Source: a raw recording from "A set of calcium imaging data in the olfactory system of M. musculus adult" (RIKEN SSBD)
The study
In vivo two-photon GCaMP imaging (Olympus FV1000) of the adult mouse olfactory system: sensory neuron cell bodies, their axon terminals in olfactory bulb glomeruli, and mitral/tufted cells. The collection was made to compare activity during nasal airflow (natural breathing, artificial sniffing or continuous flow) and during odors at several dilutions.

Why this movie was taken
It is one trial (trial 1, field anterior3) of a series at different airflow rates (50, 100, 200, 300); here the rate is 100, probably mL/min. GCaMP (variant not recorded) in olfactory sensory neuron axon terminals in glomeruli reports calcium. Both panels show the same 509 x 509 µm field, 1.99 µm per pixel. Left: fluorescence in gray, fixed contrast. Right: dF/F against the mean of 0-9 s: black no change, red +12%, yellow +32%, white +60% or more, blue -10%, cyan -20%. There are 104 frames, 0.429 s apart, from 0.0 to 44.2 s, as a 3-frame running mean. Stimulus times are not recorded; onset at about 13 s is only inferred from sampled trials of the series, and the end is unknown. Motion and bleaching are not corrected. The scan is too slow to resolve sniffs, and fast flicker or banding may be aliasing. The recording was not chosen for what it shows and may be uneventful.

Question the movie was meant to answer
Does calcium signal in the sensory axon terminals change during nasal airflow at this rate, and if so, when and in which glomeruli?

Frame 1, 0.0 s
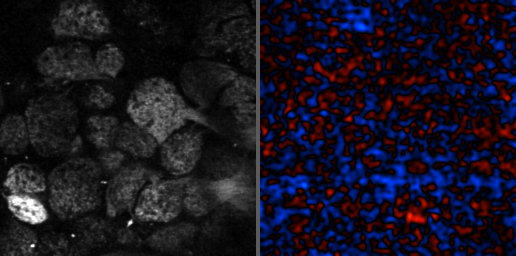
Sensory axons from the nose end here in the olfactory bulb's glomeruli, rounded knots of neuropil up to about 110 µm across. From other work, each glomerulus collects axons from neurons sharing one odorant receptor, which synapse onto mitral, tufted and periglomerular cells. Spikes arriving from the nose open presynaptic calcium channels; the calcium triggers glutamate release and brightens GCaMP, while local GABA and dopamine can restrain that entry. Many olfactory sensory neurons also respond to mechanical pressure, through the same cAMP cascade that odorants use, so airflow alone might drive some glomeruli. That is what this trial tests.

About twenty glomeruli are visible, separated by dim gaps where unlabelled juxtaglomerular cells probably sit. A tapering axon bundle joins the large central glomerulus, and other fibres fan in beside it. One small glomerulus is far brighter than its neighbours, but resting brightness mixes GCaMP level, axon density, depth and resting calcium, so it need not be more active.

The terminals appear to be at rest: deviations from baseline are mostly fine speckle that ignores glomerular borders. Slight elevation in one lower glomerulus and a dip in the uppermost could be weak spontaneous or breathing-linked activity, or motion; the band of low signal crossing several glomeruli suggests motion or scan aliasing.

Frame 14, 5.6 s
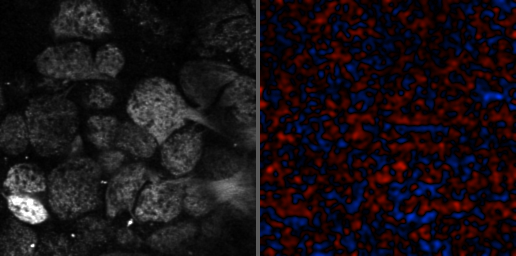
The sensory terminals stay at rest: no glomerulus shows a sustained, glomerulus-wide calcium rise, and their resting GCaMP brightness looks unchanged. The uppermost glomerulus's initial dip is gone by 1.7 s, so it was not a lasting fall in presynaptic calcium. The lower glomerulus is patchily elevated up to about 2.6 s, then near or slightly below baseline. That could be weak spontaneous or breathing-driven input fading, but at roughly the size of the flicker it is not a clear event. The broad dim band has also gone, and thin streaks now cross the central glomeruli along scan lines, which fits tissue motion or aliasing better than axon activity.

Flat does not mean silent. Steady firing would be absorbed into the baseline, which includes these frames, and averaging would blur calcium pulses from individual breaths. The terminals could therefore be carrying tonic or sniff-locked input, perhaps held down by presynaptic inhibition, without showing it here.

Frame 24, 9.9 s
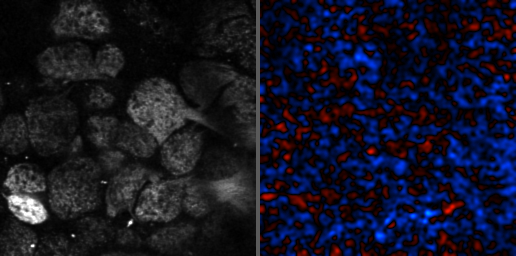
The sensory terminals still show no glomerulus-wide calcium rise, so any airflow-driven input has yet to appear, as expected if airflow starts near 13 s. Instead the signal drifts slightly below baseline from about 7.7 s, most clearly among the glomeruli and incoming fibres nearest the axon fan. The decline crosses glomerular borders and includes the dim gaps. Reduced spontaneous firing or stronger presynaptic inhibition should mainly dim the terminals and follow glomerular outlines, so a slow focus shift, bleaching or changing blood absorption is more likely than a shared fall in presynaptic calcium.

One small patch, in the little glomerulus beside the fan, stays elevated from 8.6 to 9.9 s. It outlasts the frame averaging, so it could be local calcium entry in a few axons. But it fills only part of the glomerulus, and a dip borders the neighbouring glomerulus nearby, a pairing that slight tissue displacement could also produce.

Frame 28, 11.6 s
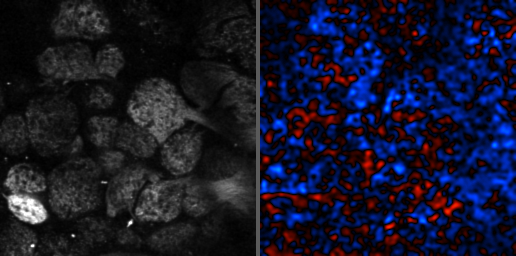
The sensory terminals still receive no input strong enough to raise calcium across a whole glomerulus, which fits airflow not yet having started. Weak patchy elevation does gather in the lower central glomeruli from about 10.7 s, including a small dim one, but it stays near flicker size, ignores their outlines and looks unlike a shared volley arriving from one receptor's axons.

The clearest steady changes instead trace edges. A thin dip lines one margin of the large central glomerulus from 10.7 s, while a narrow rise marks the border between the brightest glomerulus and its partner and runs on along the scan line. Slight tissue displacement, probably from breathing, pulse or slow drift, explains these better than calcium entry. The fan and nearby neuropil remain below baseline, consistent with focus shift.

The patch beside the fan persists to 11.6 s although its neighbouring dip has faded, so local activity in a few axons remains possible but unproven.

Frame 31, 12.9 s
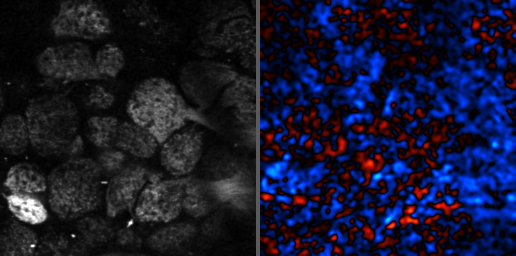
The sensory terminals remain near rest up to the inferred airflow onset, with no glomerulus-wide calcium rise. If airflow has already begun, it has not yet recruited a receptor's axons strongly enough to show, and the three-frame average would soften the first moments of a response.

The best candidate for local activity is the small dim glomerulus among the lower central ones. Its patch holds near 6-7% from 12.0 to 12.9 s, outlasting the averaging, so a few axons there may be admitting calcium before any stimulus. A dip along its lower side makes slight displacement or focus shift at least as likely.

The largest change within one outline is a loss: the partner of the brightest glomerulus falls to about 7% below baseline at 12.0-12.9 s. The tissue has moved about 0.4 µm and the whole field is 2-3% down, so this is probably optical rather than presynaptic inhibition. Tissue shift also suits the larger glomerulus below, where a rise strengthens along its lower border beside a dip near a bright speck. The fan and surrounding neuropil stay below baseline together, still more like focus drift or bleaching.

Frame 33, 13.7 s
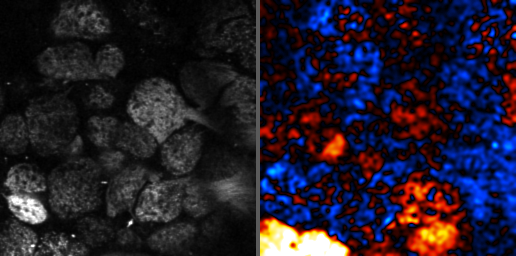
Sensory axons in a subset of glomeruli are now admitting calcium, the first clear evoked response. It fits the inferred airflow onset, though trace odor or a sniff cannot be excluded. Two neighbours below the brightest glomerulus jump from baseline at 12.9 s to 60% or more by 13.7 s and brighten visibly in raw GCaMP. A lower glomerulus far from them reaches about 30%, while the larger one above it and a small wedge-shaped one respond more weakly; the large central one shows only a faint rise.

These rises fill glomerular outlines, while the brightest glomerulus and the axon fan do not join in. Synchronous firing of axons sharing a receptor explains this better than motion. Receptor types probably differ in mechanical or chemical sensitivity, with presynaptic inhibition perhaps adjusting the size.

The lowest glomeruli appear first, at 13.3 s, but stronger signals emerge sooner, and the scan may reach them last, so this order need not be neural latency. The dim lower-central patch has not grown, weakening its case as a response.

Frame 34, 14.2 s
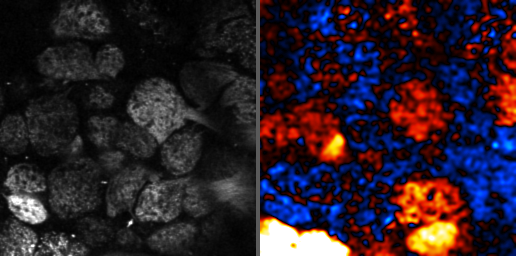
The evoked response is spreading to more receptor groups and deepening, so incoming spikes are still driving calcium into the terminals faster than it is cleared. The large central glomerulus, only faintly elevated at 13.7 s, now rises about 8% across its outline, and terminals in the neuropil at the tissue edge above the axon fan reach about 14%. The wedge-shaped glomerulus and the lower pair also climb, the lowest to about 40%. The two strongest are at the display ceiling, but their raw GCaMP response still grows 1.6- to 1.8-fold. Frame averaging and scan order blur the onset. Even so, the strong pair and the lower pair already had over half of their present signal at 13.7 s, the large central and tissue-edge terminals only about a quarter to a third, so these recruits are probably slower as well as weaker.

The brightest glomerulus starts to change in the opposite direction, dimming about 7% across its outline, the first sign that its axons lose calcium while others gain it.

The central glomerulus's rise largely stops where its axon bundle begins, and the fan stays below baseline. Calcium channels and release sites concentrate in terminals, which probably explains this, although the fan may serve non-responding glomeruli. Small unresponsive holes in the upper of the lower pair could be dendrites or vessels between active axons.

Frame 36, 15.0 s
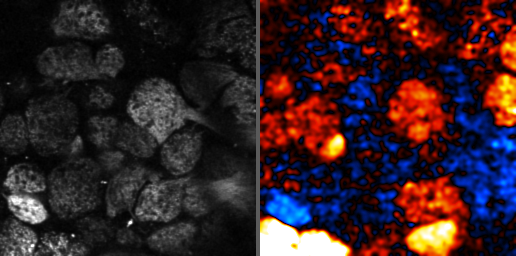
Airflow-evoked input, if that is the stimulus, is now pushing receptor groups in opposite directions. The brightest glomerulus falls progressively from about 7% below baseline at 14.2 s to about 13% by 15.0 s, across its outline, while the strongly active pair beside it stays at the display ceiling. Its axons probably lose tonic firing, or interneurons restrain their calcium entry through GABA or dopamine. Lateral inhibition from the active pair is the less likely route, since in other work GABA-B restraint of these terminals is largely confined within a glomerulus (PMC7335155). The tissue has moved less than 0.5 µm, too little to dim it this much, and a focus change would have to spare its partner.

The fastest receptor groups have just peaked. The strong pair and the lower pair top out at about 14.6 s; by 15.0 s one strong member has already lost some 15% of its raw response, and the upper of the lower pair eases from about 18% to 12%, perhaps through adaptation, while the lowest slips only slightly.

Slower groups are still loading. Terminals at the tissue edge above the fan climb from about 14% to 27% on average, a second group above them reaches about 20%, and the dim, speckled neuropil near the uppermost glomeruli and a small dim glomerulus join at 12-13%. The uppermost glomerulus lifts weakly, about 6%. The unresponsive holes in the lower pair are less distinct, weakening the suggestion of fixed dendrites or vessels.

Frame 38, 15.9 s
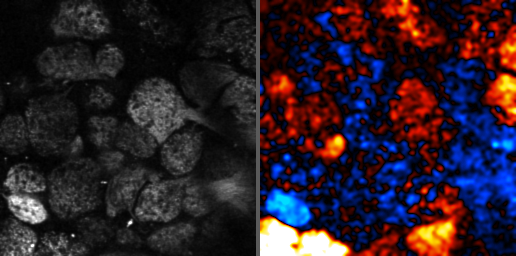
The terminals have passed from calcium build-up to decay, and the strongest receptor groups decay along with the weaker ones. The display ceiling hides it, but raw GCaMP in the strong pair shows the response already about 25% and 45% below its peak. From 15.0 to 15.9 s the large central glomerulus and its broad, dim counterpart decline in step to about half, the wedge-shaped one drops from about 39% to 25%, and the lowest from 44% to 26%. The upper of the lower pair is back at baseline on average.

Clearance is outpacing calcium entry so widely and so soon that firing has probably adapted in the nose. In other work, habituation of glomerular responses to a long odor arises mainly in the sensory neurons rather than at their synapses (PMC4585128). Presynaptic inhibition may add to it, and a brief stimulus ending is still possible.

The tissue-edge terminals, the small dim glomerulus and the speckled neuropil near the uppermost glomeruli largely hold, so the axon groups differ in time course.

The brightest glomerulus sinks further, to about 16% below baseline, within its own outline. Its partner stays near baseline, which favours reduced calcium entry over general focus drift.

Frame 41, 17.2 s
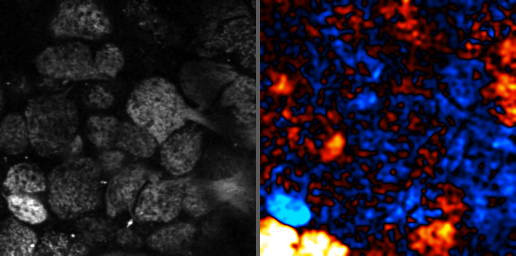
The early decay is levelling off, leaving a smaller sustained input in some receptor groups and none in others. The strong pair stays near the display ceiling, but its raw GCaMP response fell to about 60% and 40% of its peak by 17.2 s and is now nearly flat. The large central glomerulus loses its outline in steps and is a patchwork around baseline by 17.2 s, as is its broad, dim counterpart. The wedge-shaped glomerulus keeps about 20%, and the lowest and the tissue-edge terminals about 15%; the speckled upper neuropil is fading.

This fits firing that adapts to a continuing stimulus. In other work, calcium-calmodulin feedback onto the transduction channels of olfactory neurons produces such adaptation (PMC7198493). A stimulus that had simply ended would be expected to let the strong pair fall on toward baseline rather than level off.

The brightest glomerulus reaches about 20% below baseline almost uniformly, the display floor, while its partner stays near zero. Its loss deepens while the active pair's signal shrinks, so it does not follow the pair's strength; lost tonic firing is therefore a simpler explanation than inhibition driven by the pair, though not proven.

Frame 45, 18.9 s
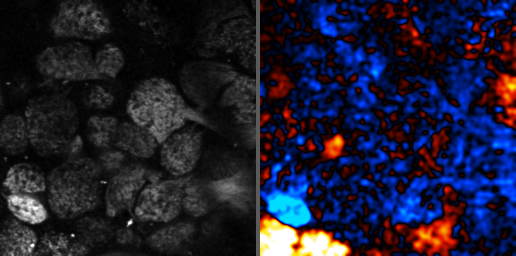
The surviving receptor groups are settling onto a sustained level, while the weaker ones keep clearing calcium slowly and unevenly. From 17.2 to 18.9 s the strong pair's raw GCaMP response barely changes, at about 60% and 40-45% of its peak. The small dim glomerulus falls from about 14% to 7%, and the speckled upper neuropil shrinks to scattered remnants near 1%. The tissue-edge terminals lose their upper part but hold about 13% on average lower down, with spots near 25-30%. The wedge-shaped and lowest glomeruli ease only slightly, near 19% and 14%. These unequal time courses probably mean adaptation or presynaptic inhibition differs among axon groups. Such sustained signals suggest input continues, although slow clearance after the stimulus ended remains possible.

Above the lowest glomerulus, its larger neighbour now averages about 5% below baseline, an undershoot that could be inhibition or lost tonic firing but only modestly exceeds the field-wide drift of nearly 3%.

The brightest glomerulus stays at the display floor, its raw GCaMP about 21% below baseline. Its partner has begun to dip near their shared border, which slightly weakens the argument against focus drift or displacement.

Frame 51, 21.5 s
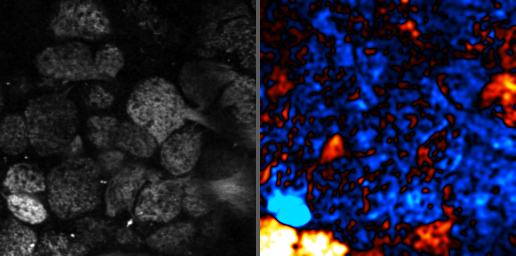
The evoked response has settled into a plateau, so calcium entry in the surviving receptor groups probably still balances clearance. From 18.9 to 21.5 s the tissue-edge terminals hold about 15%, with spots near 25-30%, and the strong pair's raw GCaMP response slips only slightly. In other work, GCaMP signals in these terminals usually fall within a few seconds once firing stops. A level calcium signal therefore favours continuing input over slow clearance after the stimulus ended. The wedge-shaped and lowest glomeruli ease slightly but stay elevated within their outlines, which suits partial adaptation.

Suppression is still growing. The brightest glomerulus fills more uniformly at the display floor, and its raw GCaMP falls on from about 21% to 26% below baseline while the pair is steady. A weaker loss now fills the larger neighbour of the lowest glomerulus, about 8% below baseline against 3-4% for the field; it responded at onset, so its axons may have lost tonic firing through adaptation.

Slight tissue displacement is growing, to about 0.7 µm overall and 1.1 µm at the glomerulus below the large central one, which pairs a patchy rise with dips along opposite borders. Neither is good evidence of calcium change. A sideways shift this small would alter the brightest glomerulus by under 1%, so it cannot explain its uniform fall; focus drift would have to act on it alone.

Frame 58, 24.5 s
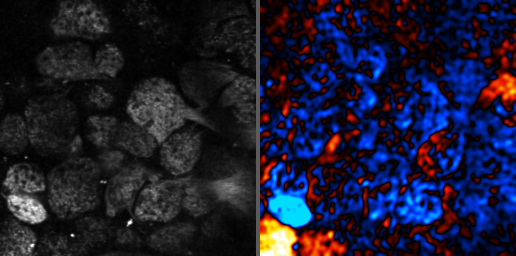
Input to the strongest receptor groups now appears to be shutting off, so their terminals are clearing calcium faster than it enters. The strong pair holds its plateau through 23.2 s, then both members fall together: one loses about three-quarters of its raw response by 24.5 s, down to about 12-20%, the other only about a fifth. The lowest glomerulus, already easing, falls from about 8% to baseline over the same second. This near-common drop fits the stimulus ending at about 23.5 s better than gradual adaptation, although a change in breathing could do the same. Such rapid clearance makes the earlier idea that the stimulus ended near 16-17 s, leaving only slowly clearing calcium, unlikely.

Terminals at the tissue edge still hold about 13-15%, with spots near 25%, so not every group has switched off. The suppressed glomerulus remains at the display floor, but its raw GCaMP, lowest at about 28% below baseline near 22.3 s, has turned and is about 23% below by 24.5 s. Release from suppression therefore begins within about a second of the pair's switch-off.

Below the large central glomerulus, the opposing rise and dip sharpen as it shifts about 1.4 µm, and the wedge-shaped one narrows to a streak; tissue shift probably contributes to both.

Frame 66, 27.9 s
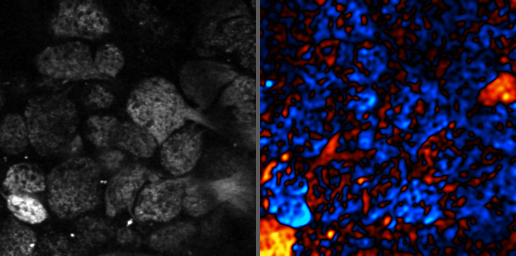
Release from suppression continues as the strongest receptor groups lose their calcium, so the two opposite responses unwind together. One member of the strong pair falls within about 2 s to near baseline by 25.7 s. The other, from about 44% on average at 24.5 s, declines smoothly to about 23% by 27.9 s, halving in roughly 3 s. Its neighbour's response was as large and cleared far faster with the same indicator, so residual firing, or slower calcium clearance peculiar to these axons, explains the tail better than indicator kinetics.

The brightest glomerulus climbs steadily from about 19% below baseline at 24.9 s to 11-12% below by 27.0 s, lowest along its lower edge. Its course resembles the slow member's more than the fast one's. Recovery in step with the end of input favours lost tonic firing or presynaptic inhibition over bleaching or one-way focus drift. Timing alone cannot separate the first two, and displacement may explain the lower rim.

The tissue-edge terminals respond to the offset too: their lower part drops out, leaving a compact core that dips from about 17% at 24.0 s to 13-14%, then edges up by 27.9 s. Below the large central glomerulus, the opposing rise and dip soften, suggesting that displacement is partly relaxing.

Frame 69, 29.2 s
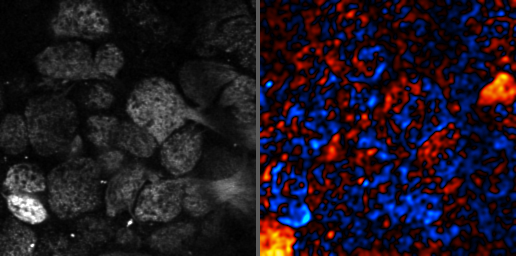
Of the two receptor groups still responding, one keeps losing calcium while the other gains some about five seconds after the apparent end of input. The surviving member of the strong pair slides from about 23% to 19% on average, continuing its smooth tail. The tissue-edge terminals rise from about 14% at 27.5 s to about 20% at 29.2 s within a sharp outline. Field-wide brightness lifts about two points over the same time, so part of that gain is optical; the rest may be a late burst of firing in those axons.

The brightest glomerulus keeps recovering, from about 11% to 4% below baseline, its upper interior approaching baseline by 29.2 s and the main dip left along its lower edge. Because many uninvolved glomeruli lift with it from about 28.8 s, perhaps a third of this step is optical. That shared reversal makes bleaching unlikely as the main cause of the field-wide drift; focus or blood absorption could reverse.

The large central glomerulus and the one below it still rise along the upper side and dip along the lower, as a common tissue shift would produce, rather than new calcium entry. The shift is easing, from about 1.4 µm at 24.5 s to about 0.8 µm for the lower of the two.

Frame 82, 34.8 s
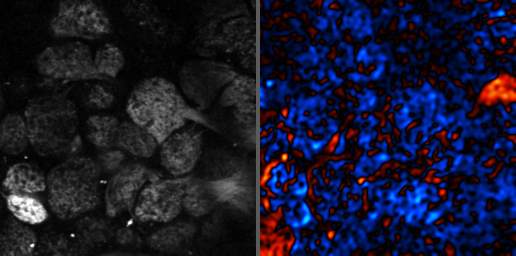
The last strongly driven receptor group is now winding down, while the tissue-edge terminals keep most of their calcium. The surviving member of the strong pair declines steadily from about 19% to 6% on average, with patches near 10%. The whole tail follows roughly one exponential with a time constant of about 5 s, against about 0.7 s for its former partner. This is not a second switch-off; firing in its axons probably decays progressively after the apparent stimulus end. Slower clearance in these particular terminals cannot be excluded.

The tissue-edge terminals peak near 20-22% around 30-31 s, ease to about 15% by 31.8 s, then stay near there. Some ten seconds after the apparent end, that suggests persistent firing, though displacement may contribute to their sharp border.

The brightest glomerulus stays well above its earlier trough, within about 1-6% of baseline and dipping briefly around 33 s, so its release from suppression largely persists. Meanwhile many glomeruli sink together below baseline by 34.8 s, and the patchy rise below the large central glomerulus breaks up. The shared lift at 29 s was therefore temporary, more like fluctuating focus or blood absorption than neural recovery.

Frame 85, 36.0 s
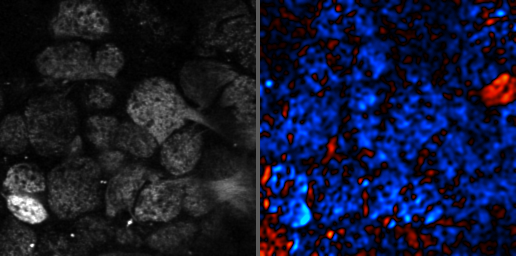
The last two responding receptor groups are now losing calcium together, so the firing that outlasted the apparent stimulus is probably weakening. The tissue-edge terminals, which had averaged about 16% near 34 s, fall to about 11% by 36.0 s and lose the tail beside their rounded core. The surviving member of the strong pair is down to about 4-5%, in patches up to 10%. However, glomeruli across the field sink about two percent further below baseline over the same time, so optical drift explains part of both falls, though probably not the whole tissue-edge loss.

The wedge-shaped glomerulus keeps only a streak of about 12-15%, too narrow to separate lingering calcium from tissue shift.

The brightest glomerulus is not clearly suppressed again. It dips most along the margin facing the interior of the field, while a rise lines the opposite margin, and its partner shows a similar pairing. Sideways displacement of about 1 µm explains this better than renewed presynaptic inhibition.

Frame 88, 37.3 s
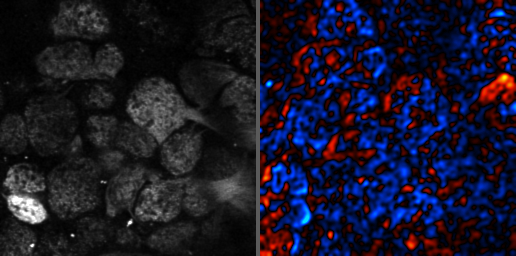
No new volley reaches the terminals here; the tissue shifts slightly and the field-wide drift partly reverses. Between 36.5 and 37.3 s, glomeruli lift together from below baseline, too broadly for axons of particular receptor types. The large central glomerulus rises along its upper, outer margin, and a paired glomerulus near the top brightens along its rim, as displacement would produce.

The tissue-edge terminals show spots of 25-30% along their upper side, with a dip opening just below them, but their average gains only a point or so, from about 11% to 12%, no more than the field. Movement and the shared lift therefore account for the change, and their underlying calcium is probably steady. My suggestion at 36.0 s that their firing was weakening looks premature, since part of that fall was optical.

The surviving member of the strong pair stays patchy at about 5%, consistent with a nearly spent response. The brightest glomerulus keeps its interior near baseline, with the dip narrowed to a crescent along one margin, so its release from suppression persists.

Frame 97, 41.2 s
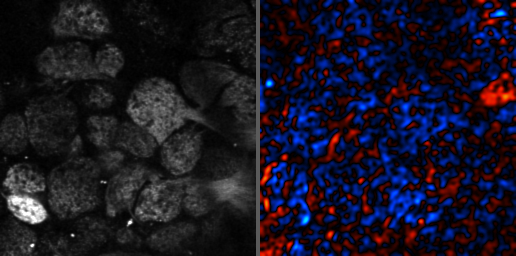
The terminals are close to their pre-stimulus state, with one receptor group still holding a little calcium. The tissue-edge terminals ease from about 13% near 37.8 s to 10% by 38.6 s, then stay at about 8-9% as a rounded core through 41.2 s. The dip below them fades as the bright upper side does, supporting displacement as the source of that brief peak. The core outlasts it, so those axons probably keep firing weakly, although a lasting focus change remains possible.

The surviving member of the strong pair is patchy, averaging about 6% at most, with no second volley. The brightest glomerulus's marginal dip spreads inward around 39.5-39.9 s, then shrinks to a small spot, too brief and lopsided to show renewed presynaptic inhibition.

Where the axon fan narrows beside a small glomerulus, a weak rise of about 10% appears by 38.6 s, peaks near 39.5 s and fades. The adjacent glomerulus stays below baseline, so shifting tissue or focus is likelier than a volley in those axons.

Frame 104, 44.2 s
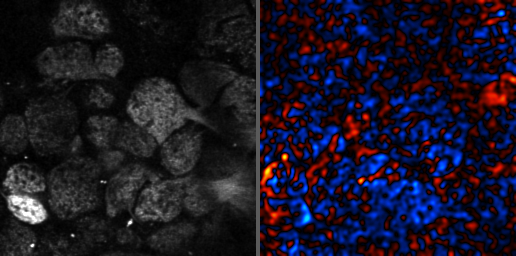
The terminals end the trial near their resting calcium, with no second volley. The tissue-edge group still averages about 6-10%, with spots to 20%, some twenty seconds after the apparent stimulus end. It strengthens slightly around 42.9 s, but many glomeruli lift with it and then sink, so that bump is probably optical. Weak firing or a lasting focus change could explain what remains. The surviving member of the strong pair fades into scattered patches near noise.

A small central glomerulus gains a patch of about 12-15% along one side from 42.9 s. Nearby, a bright speck and the upper border of a lower central glomerulus rise beside a dip, so tissue shift is likelier than local calcium entry. The brightest glomerulus keeps only its marginal dip, without renewed suppression.

Overall, selected receptor groups gained terminal calcium from about 13.3 s, most adapted within three seconds, and one apparently lost it, with most changes reversing after about 23.5 s. Other trials of this field repeat the onset, the suppression and the offset, so a timed stimulus very probably drove them; without recorded stimulus times or an odor-free control, trace odor in the stream cannot be separated from airflow itself.

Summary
Olfactory sensory axons carry spikes from the nose into glomeruli, which in other work each collect axons sharing one odorant receptor. Spikes open presynaptic calcium channels, releasing glutamate and brightening GCaMP. Until 12.9 s the terminals showed only flicker and drift. From 13.3 s calcium rose in a subset of glomeruli; two neighbours passed the 60% display ceiling by 13.7 s, and weaker, slower groups joined until about 15 s. Most responses peaked near 14.6 s and then fell together, the strong pair to about 60% and 40% of its peak by 17.2 s, although the display ceiling hides this. The large central glomerulus returned to baseline, while the strong pair, wedge-shaped, lowest and tissue-edge terminals held a plateau, which fits adapting sensory firing. The brightest glomerulus instead lost calcium signal from 14.2 s, reaching about 28% below baseline near 22 s. Around 23.5 s input apparently stopped: one strong glomerulus returned to baseline by about 25.7 s, the other decayed over some ten seconds, and the suppressed glomerulus largely recovered by 30 s. By 44.2 s most terminals were near rest, the tissue-edge group at about 6-10%. Later changes elsewhere mostly suggested tissue shift of about 1 µm or focus drift.

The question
Largely answered. Terminal calcium clearly changed in selected glomeruli: the 0.0 s frame shows rest and 13.7 s the response. The adjacent strong pair rose most, followed by the lowest glomerulus, the wedge-shaped one and the tissue-edge terminals; the large central one rose weakly, about 13%. At 18.9 s the sustained responses persist beside the suppressed brightest glomerulus. At 29.2 s only one of the pair and the tissue-edge terminals remain clearly elevated, and 44.2 s is near rest. Five other trials of this field repeat the onset at about 13.3 s and the suppression, and the responses end near 23.5-24 s; several glomeruli respond more strongly at rates 200 and 300 than at 50 and 100. That supports a flow-dependent stimulus, but without recorded times or an odor-free control, trace odor carried by the air cannot be excluded. Drift blurs weak changes.

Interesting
1. The brightest glomerulus lost signal while its neighbours gained it, and recovered as input ended. Sideways movement cannot produce this, and it recurs in all five other trials, deepening from about 22% at rate 50 to 42% at rate 300, so I am confident of the dip. Its axons may lose tonic firing or be inhibited. Inhibition driven by the adjacent pair is less likely: the dip deepens while the pair's signal falls, persists at rate 50 when the pair has largely run down, and in other work GABA-B restraint of these terminals is mostly within a glomerulus (PMC7335155). Recording its sensory neurons in the nose, or blocking GABA-B and D2 receptors, with a calcium-independent reference fluorophore to exclude focus change, would test this.

2. Two strongly driven neighbours switched off differently, with time constants of about 0.7 s and 5 s, and similar values recur at rates 100 to 300. With the same indicator and similarly large signals, continued firing in one set of axons, or slower clearance there, could explain this. Brief nerve stimulation to measure clearance could separate them.

3. The tissue-edge terminals stayed elevated about twenty seconds after the apparent offset, with a small second rise near 30 s. The late signal also appears in other trials and is largest at rate 300, so movement alone is unlikely; persistent sensory firing or retained stimulus is possible. Longer recordings with breathing monitored, and nostril occlusion after offset, would show whether ongoing nasal input sustains it.

